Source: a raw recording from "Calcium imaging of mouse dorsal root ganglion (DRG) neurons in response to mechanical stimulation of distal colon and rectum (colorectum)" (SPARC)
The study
The authors keep mouse colorectum, spinal nerves and DRGs connected ex vivo in warm Krebs solution and image ganglion responses to mechanical and chemical stimulation of the colorectum, to learn which neurons respond and in which ganglia they lie.

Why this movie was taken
It is one of many recordings covering ganglia T12 to S1. This is the T13 ganglion of mouse 20200930 (saline group); the file name gives graded distension (steps from 15 to 60 mmHg). VGLUT2 sensory neurons express GCaMP6f (brighter when calcium rises); widefield. Left: fluorescence as deposited, reduced in size. Right: the same field, aligned, showing each spot's rise over baseline relative to its surroundings (black none, white 6%), lightly smoothed; it hides changes shared by the whole field, and focus shifts, movement, debris or dust can light it up. 175 frames, one in 7 of 1225, so brief events can be missed. Stimulus onsets, frame times and scale are not recorded; complete recordings in this series last about 30 to 35 s. Only a small share of a ganglion's neurons serve the colon. The recording was not chosen for its content and may be uneventful.

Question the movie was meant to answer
Do any neurons in this ganglion change their calcium signal during colorectal distension, and if so, where and when?

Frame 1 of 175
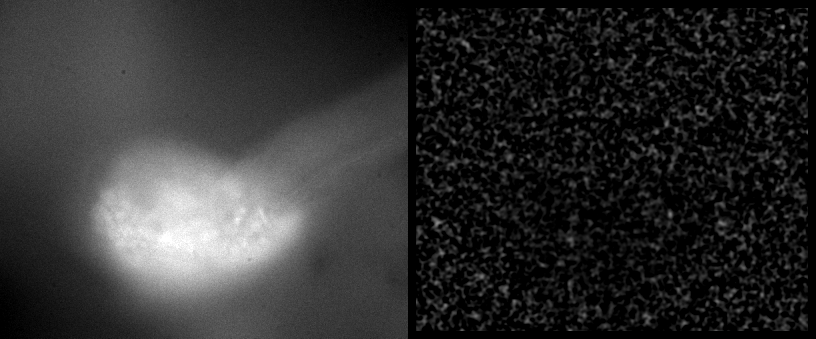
The T13 ganglion is a packed cluster of sensory cell bodies at the end of a nerve or root, whose faint lengthwise streaks are probably axon bundles. Each neuron is pseudounipolar: one branch runs to the periphery, the other to the spinal cord. In colonic afferents generally, stretching the gut wall opens mechanically gated channels in the endings. If the endings reach threshold, spikes travel up the axon and can invade the soma, where voltage-gated calcium channels open and GCaMP6f brightens, then dims over a second or so as calcium is cleared. Graded distension should therefore recruit low-threshold neurons first and high-threshold ones, likely including nociceptors, at higher pressures. Few T13 neurons serve the colon, since most supply skin, muscle and other viscera, so even a good response may involve only one or two cells.

The ganglion now looks quiet. Its steady glow comes from resting GCaMP6f summed through many layers of cells plus tissue autofluorescence, and the brighter patches near its margins are probably superficial somata with more indicator or higher resting calcium. The rise map shows mainly speckle, weaker over the bright ganglion than around it, so a firing soma would be easiest to see there. One brighter fleck near the nerve-side somata and another in the lower-middle somata cannot be told from noise unless they persist.

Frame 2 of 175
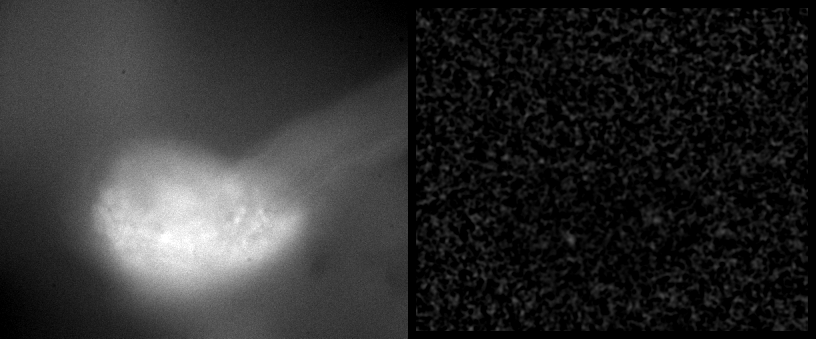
The ganglion still shows no clear response. The fleck near the nerve-side somata has not held its place, leaving only a faint, diffuse smudge nearby. If this recording has the usual length, about 0.2 s separates these frames. A soma calcium transient usually lasts longer than that, because pumps and buffers need time to clear the calcium, so the fleck was probably noise.

One compact spot over the brightly glowing somata in the lower middle of the ganglion has held its place and now stands above the speckle, at roughly 1.5% over baseline. It could be calcium already raised in one neuron, but it is small, and a slight shift of a bright cell edge could produce it. A firing soma should brighten further or decay smoothly in the same place. The rest of the ganglion is unchanged, so there is no sign yet that distension has recruited afferents here.

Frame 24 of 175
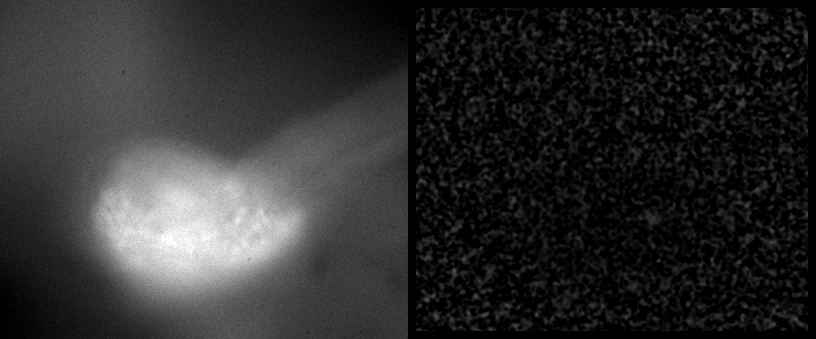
The ganglion is moved slightly soon after the start, and its neurons show no strong calcium rise over these 4 s or so, if the recording is of usual length. Near frame 8 the whole ganglion shifts sideways by less than a tenth of a cell width and stays there. Gut inflation tugging on the nerve could do this, so pressure may already have risen.

The lower-middle spot stayed near 1.5% until about frame 4 and had faded to about 0.5% by frame 11. A calcium transient ending in one soma would fade over this second or so, but the fade overlaps the shift, so a bright cell edge moving is at least as likely.

A patch over the clustered nerve-side somata came and went at about 1% near frames 13, 21 and now 24, all while the ganglion was displaced. A compact spot farther down the nerve-side part reached about 1.4% near frame 18 and was down to half that within about 0.6 s. Weak, intermittent firing could produce such rises, but so could small movements of sharp cell edges. None builds up as sustained afferent discharge would.

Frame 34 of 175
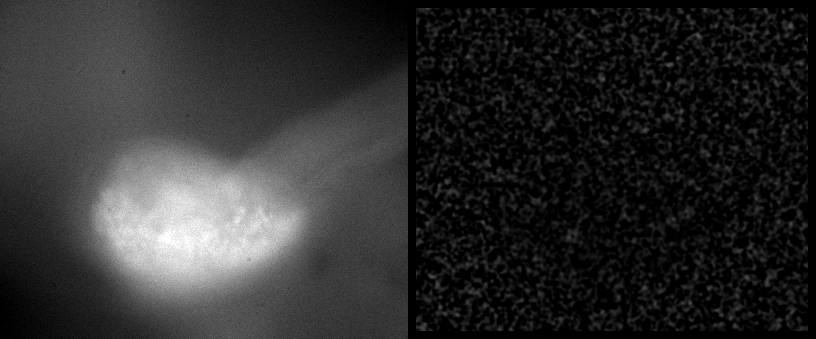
The ganglion moves back toward its starting position near frame 32, after being held displaced for 24 frames, or 4 to 5 s if the recording is of usual length. That hold is close to the 5 s pressure steps used in optical recordings of lumbosacral ganglia (PMC6513768), so a first distension step has probably just ended, though nothing here records the pressure.

Over the last second the lower-middle somata have brightened again at the site seen at the start, reaching about 1.1% near frame 31 and now fading. Holding one place for several tenths of a second fits a few spikes in one soma better than random noise does. Yet this site was bright before the ganglion moved and has brightened again around its return, so a bright cell edge sliding back into place is the simpler reading.

The patch over the nerve-side somata has done the opposite, fading as the ganglion returned. Both sites therefore depend on tissue position, and neither shows the build-up expected of sustained afferent discharge.

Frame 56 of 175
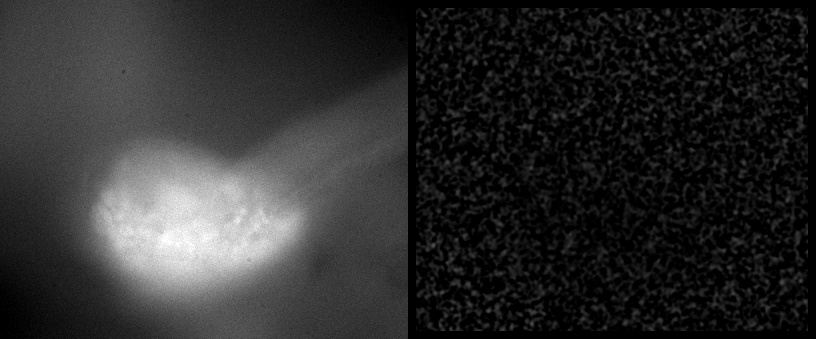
The ganglion is displaced again near frame 40 and stays there, while its neurons show no strong calcium rise over these 4 s or so, if the recording is of usual length. This repeat after a pause of about 8 frames makes a second pressure step pulling on the nerve likely, though that remains an inference.

The lower-middle spot faded to about 0.4% as the ganglion moved, then returned to about 1% near frame 53 without any further step in position. That second rise is not explained by the step itself, so weak, sparse firing in one soma remains possible, but it is small and short. The nerve-side patch only flickers at about 0.6%.

The silence carries some weight, because the speckle is weaker over the bright ganglion than outside it, so a rise of several percent in a superficial soma should stand out. A deeper colonic neuron could still fire unseen, its signal diluted by glow from the cells above it. Sustained discharge in a well-focused afferent is therefore unlikely during this probable distension step.

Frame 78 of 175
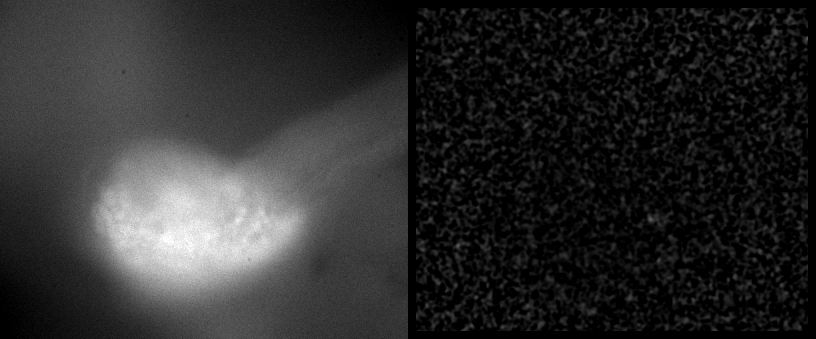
One site among the nerve-side somata brightens as the ganglion is displaced for a third time. The ganglion had moved back near frame 65, about 25 frames after the second displacement began, and jumped again near frame 73; the rise starts with that jump and reaches about 1.5% by frame 77. Two earlier holds of about 24 frames each, separated by rests of about 8, make a series of pressure steps the likely driver of the movement.

A fast onset confined to roughly one soma is what a short burst of spikes invading a cell body would give, as voltage-gated channels admit calcium faster than pumps remove it. But this site also became brighter in the earlier displaced positions and dim in the rests, as expected if a sharp, bright cell edge slides into place. It is also only half the 3% rise within 0.2 s that served to define a transient in similar lumbosacral recordings (PMC6513768). Continued growth or a smooth decay while the ganglion stays still would favour firing. No other soma brightens now, so even a real response would involve one or very few cells.

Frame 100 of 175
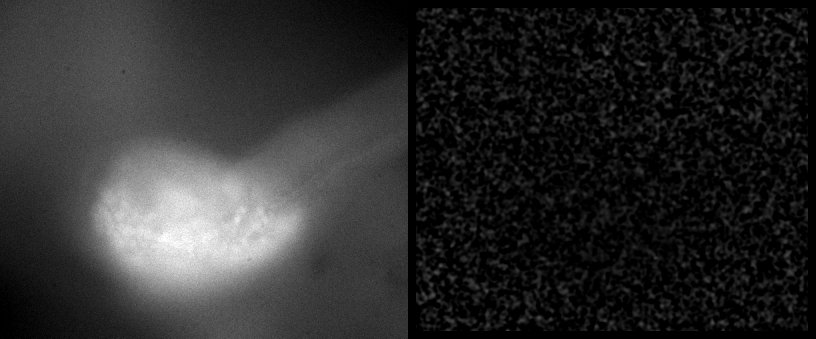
The nerve-side site does not develop the steady calcium rise that sustained firing would give. It stays near 1.3% until about frame 80, drops out for a few frames, comes back almost as strongly near frame 88, and is gone by frame 91, about 3 s after it first appeared if the recording is of usual length. A soma loaded by one burst should instead brighten and decay smoothly.

The ganglion stays displaced until about frame 97, then moves back, completing a third hold. Most of the extra brightness at this site is about what moving a bright cell edge by that distance should give. The dropouts happen without a step in position, so sparse spikes in one neuron riding on the movement cannot be excluded, though residual jitter is at least as likely.

The somata remain as sharp as before, so loss of focus does not explain the quiet elsewhere. There is no good evidence that this probable distension step has recruited a T13 afferent.

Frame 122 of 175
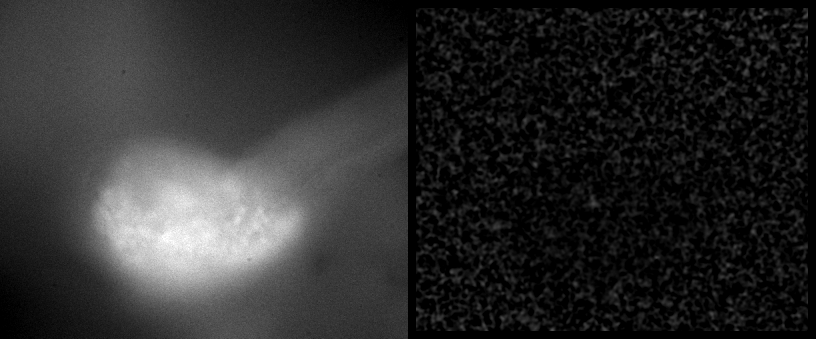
One small site in the middle of the ganglion now carries a weak calcium-like rise, during what is probably the last or highest of the pressure steps seen so far. The ganglion jumped for a fourth time near frame 106. About 10 frames later, or roughly 2 s if the recording is of usual length, a spot about the size of one soma rose to 0.8%, dipped, and has now climbed to about 1.2%.

Unlike the nerve-side and lower-middle sites, this one did not start with a shift, and the tissue around it has no strong edge to slide into view, so sideways movement explains it poorly. A high-threshold afferent firing a few spikes, with its signal diluted by glow from other layers, would look like this. But it is little above the strongest speckle elsewhere in the ganglion, so it needs to persist or decay smoothly to count.

The nerve-side somata gave only a faint flicker with the jump, and the somata look no softer than before. A smudge by the margin opposite the nerve is no stronger than the speckle beyond it.

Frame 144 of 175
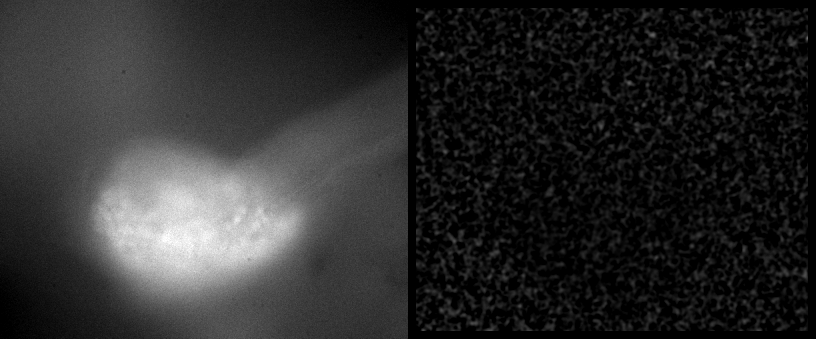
The mid-ganglion site keeps its weak rise until about frame 128, then returns to baseline around the time the ganglion moves back near frame 130. It was raised for about 13 frames in all, or 2 to 2.6 s if the recording is of usual length, and uneven, as a few spikes or short bursts in one soma would be. Its end near the probable release of pressure suits a high-threshold afferent. At 1.2% over baseline, seen once, it is a candidate rather than a proven response. The lower-middle somata stay quiet, and the nerve-side site only flickers at about 0.6 to 0.7%.

Sparse recruitment would not be surprising here. In other mouse work, low-threshold muscular stretch afferents make up about 10% of mechanosensitive splanchnic afferents against 21% in the pelvic pathway, whereas serosal and mesenteric endings generally respond only to noxious distension, above about 40 mmHg (PMC6288476). Removing T13 to L1 ganglia does weaken pain reflexes to distal colonic distension (PMC9475039), so T13 probably carries some high-threshold colonic input.

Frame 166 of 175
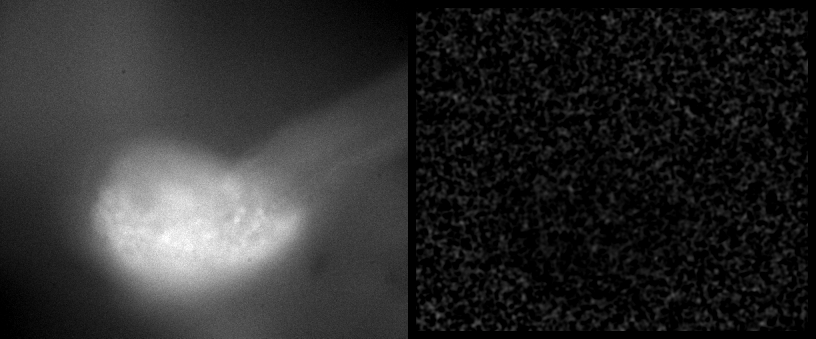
A broad, faint rise builds in the part of the ganglion opposite the nerve, though the ganglion itself makes no further jump. It grows from about frame 155, reaches about 1% near frame 163 and is still at about half that now, so it has lasted 2 s if the recording is of usual length. It is nearly twice as wide as the earlier compact spots, as a soma out of focus would be. The last displacement ended some 30 frames before its peak, so it is unlikely to be a direct response to the pressure step. A cell firing late, perhaps as the gut contracts or relaxes, would fit; so would slow settling of the tissue in depth.

The nerve-side site flickers at 0.7 to 0.9% near frames 153 and 161, close to noise, and the lower-middle somata are quiet. The somata are as sharp as before, so defocus is not a good explanation for their silence.

In other recordings, slowly adapting colonic stretch afferents keep firing while pressure is held, which should load the soma with calcium for seconds. Gaps of about 0.2 s between frames could hide a single spike, but hardly that. Spikes can also pass the axon's T-junction without fully invading the soma, so a few active afferents might go unseen.

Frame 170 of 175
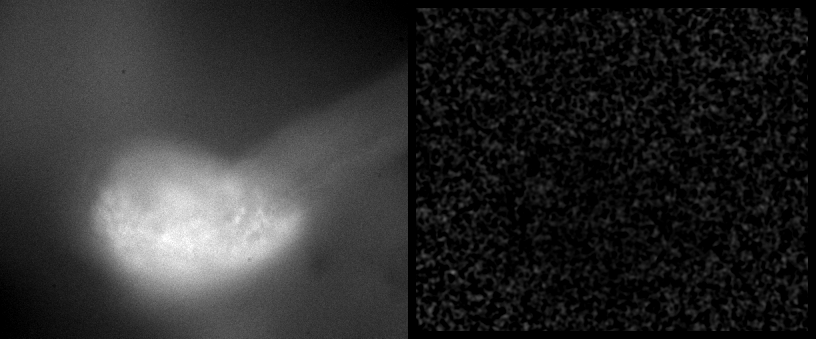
The T13 neurons show no new calcium rise over this last stretch, about 0.8 s if the recording is of usual length. The broad patch opposite the nerve lingers at about 0.6 to 0.7%, neither growing nor clearing. A single burst should by now have decayed as calcium is pumped out, so repeated weak firing in a cell out of focus or a slow change in tissue depth fits better. Nothing stays in place over the nerve-side or lower-middle somata.

Otherwise the rise map holds only shifting speckle, weakest over the ganglion itself. The strongest flicker lies over the nerve and the area around it, away from the somata, and it rearranges from one moment to the next, so it is not calcium entering a cell.

A neuron firing steadily throughout could also escape notice, because its raised calcium would be part of its own baseline. So far no superficial T13 neuron shows a strong change, although deep or weakly active colonic afferents remain possible.

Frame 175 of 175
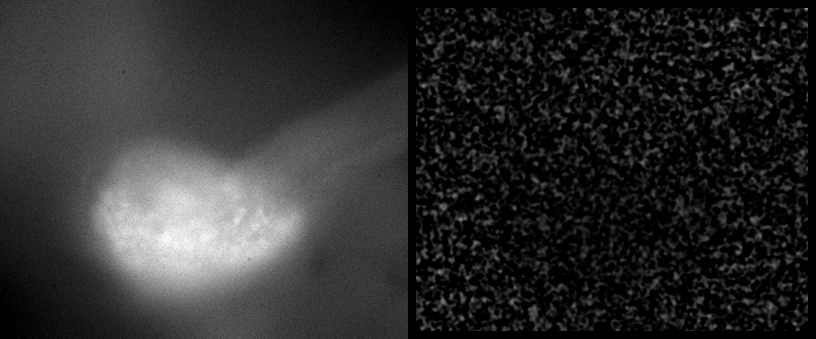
The T13 neurons end the recording near resting calcium, with no soma brightening distinctly over this last second or so if the recording is of usual length; only the faint patch opposite the nerve remains. The rise map grows stronger at the final moment, over the ganglion and around it alike, just as it was at the first. Distension-driven firing would instead light up discrete somata, so this is noise, probably because fewer frames are averaged at the ends. Ganglion, nerve and surroundings also dim together slightly, which is not a cell's calcium falling.

The answer for this focal plane is no strong response. Four displacements of the ganglion, each held 4 to 5 s, probably mark four pressure steps, so the silence most likely spans real distension. The lower-middle and nerve-side sites largely followed tissue position. The best candidate is the mid-ganglion site, weakly raised during the fourth hold, and the late patch may be a cell out of focus.

Another recording of this ganglion, with other somata in focus, moved at the same moments and contained three compact sites rising above 3%. T13 therefore does hold neurons active under this protocol; this plane mostly misses them.

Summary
T13 sensory neurons send one branch to the periphery and one to the spinal cord. In colonic afferents generally, wall stretch opens mechanically gated channels; if spikes reach the soma, calcium enters and GCaMP6f brightens, then fades as pumps clear it. Here the packed somata kept a glow from resting indicator and probably autofluorescence, with no strong calcium transient. Times assume a recording of usual length, 30 to 35 s. The ganglion was shifted slightly four times, at about frames 8 to 32, 40 to 65, 73 to 98 and 106 to 130, each for 4 to 5 s, probably by four pressure steps. A lower-middle site was raised about 1.5% before the first shift, faded as it occurred, and returned weakly near frames 31 and 53. A nerve-side site brightened mainly during the first three shifts, up to 1.5% near frame 77. A mid-ganglion site rose to 1.2% during the fourth (frames 116 to 128), and a broad patch opposite the nerve to about 1% near frame 163.

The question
No neuron gave a strong calcium change, and none reached the 3% within 0.2 s used for transients in similar lumbosacral recordings (PMC6513768). The best candidate responder is the mid-ganglion site: soma-sized, raised from about 2 s into the fourth hold until its end, and not explained by sideways movement. Seen once and weakly, it is not proof. The lower-middle and nerve-side sites mostly followed tissue position, so movement of bright cell edges is their likeliest cause. Because the shifts probably mark distension, the silence of other superficial, focused somata likely spans the stimulus. Isolated spikes, deep cells, steady firing and changes shared by the whole field remain possible. Actual pressures are unrecorded.

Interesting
First, the shifts recur at the same moments in another recording of this ganglion but not in a mucosal-shear recording from another mouse. They probably report the gut pulling on its nerve, and so give the missing stimulus timing. I am fairly confident of the link to the protocol, less of its mechanism; logged pressure beside the tracked position would test it.

Second, that other recording, with different somata in focus, holds three compact sites rising above 3%, one of them raised through much of the fourth hold. The same places stay below 1% here. T13 thus contains active neurons, and those were either out of focus or silent this time; simultaneous imaging at several depths would decide. It also shows individual somata in the upper part, which glows smoothly here, so that smoothness reflects depth rather than missing VGLUT2 neurons.

Third, the late patch opposite the nerve peaks at nearly the same frame in both recordings (163 and 161), about 6 s after the last shift. A cell out of focus could fire reproducibly after distension, but slow tissue settling could do the same; my confidence is low. Repeats with a calcium-insensitive label would separate them.

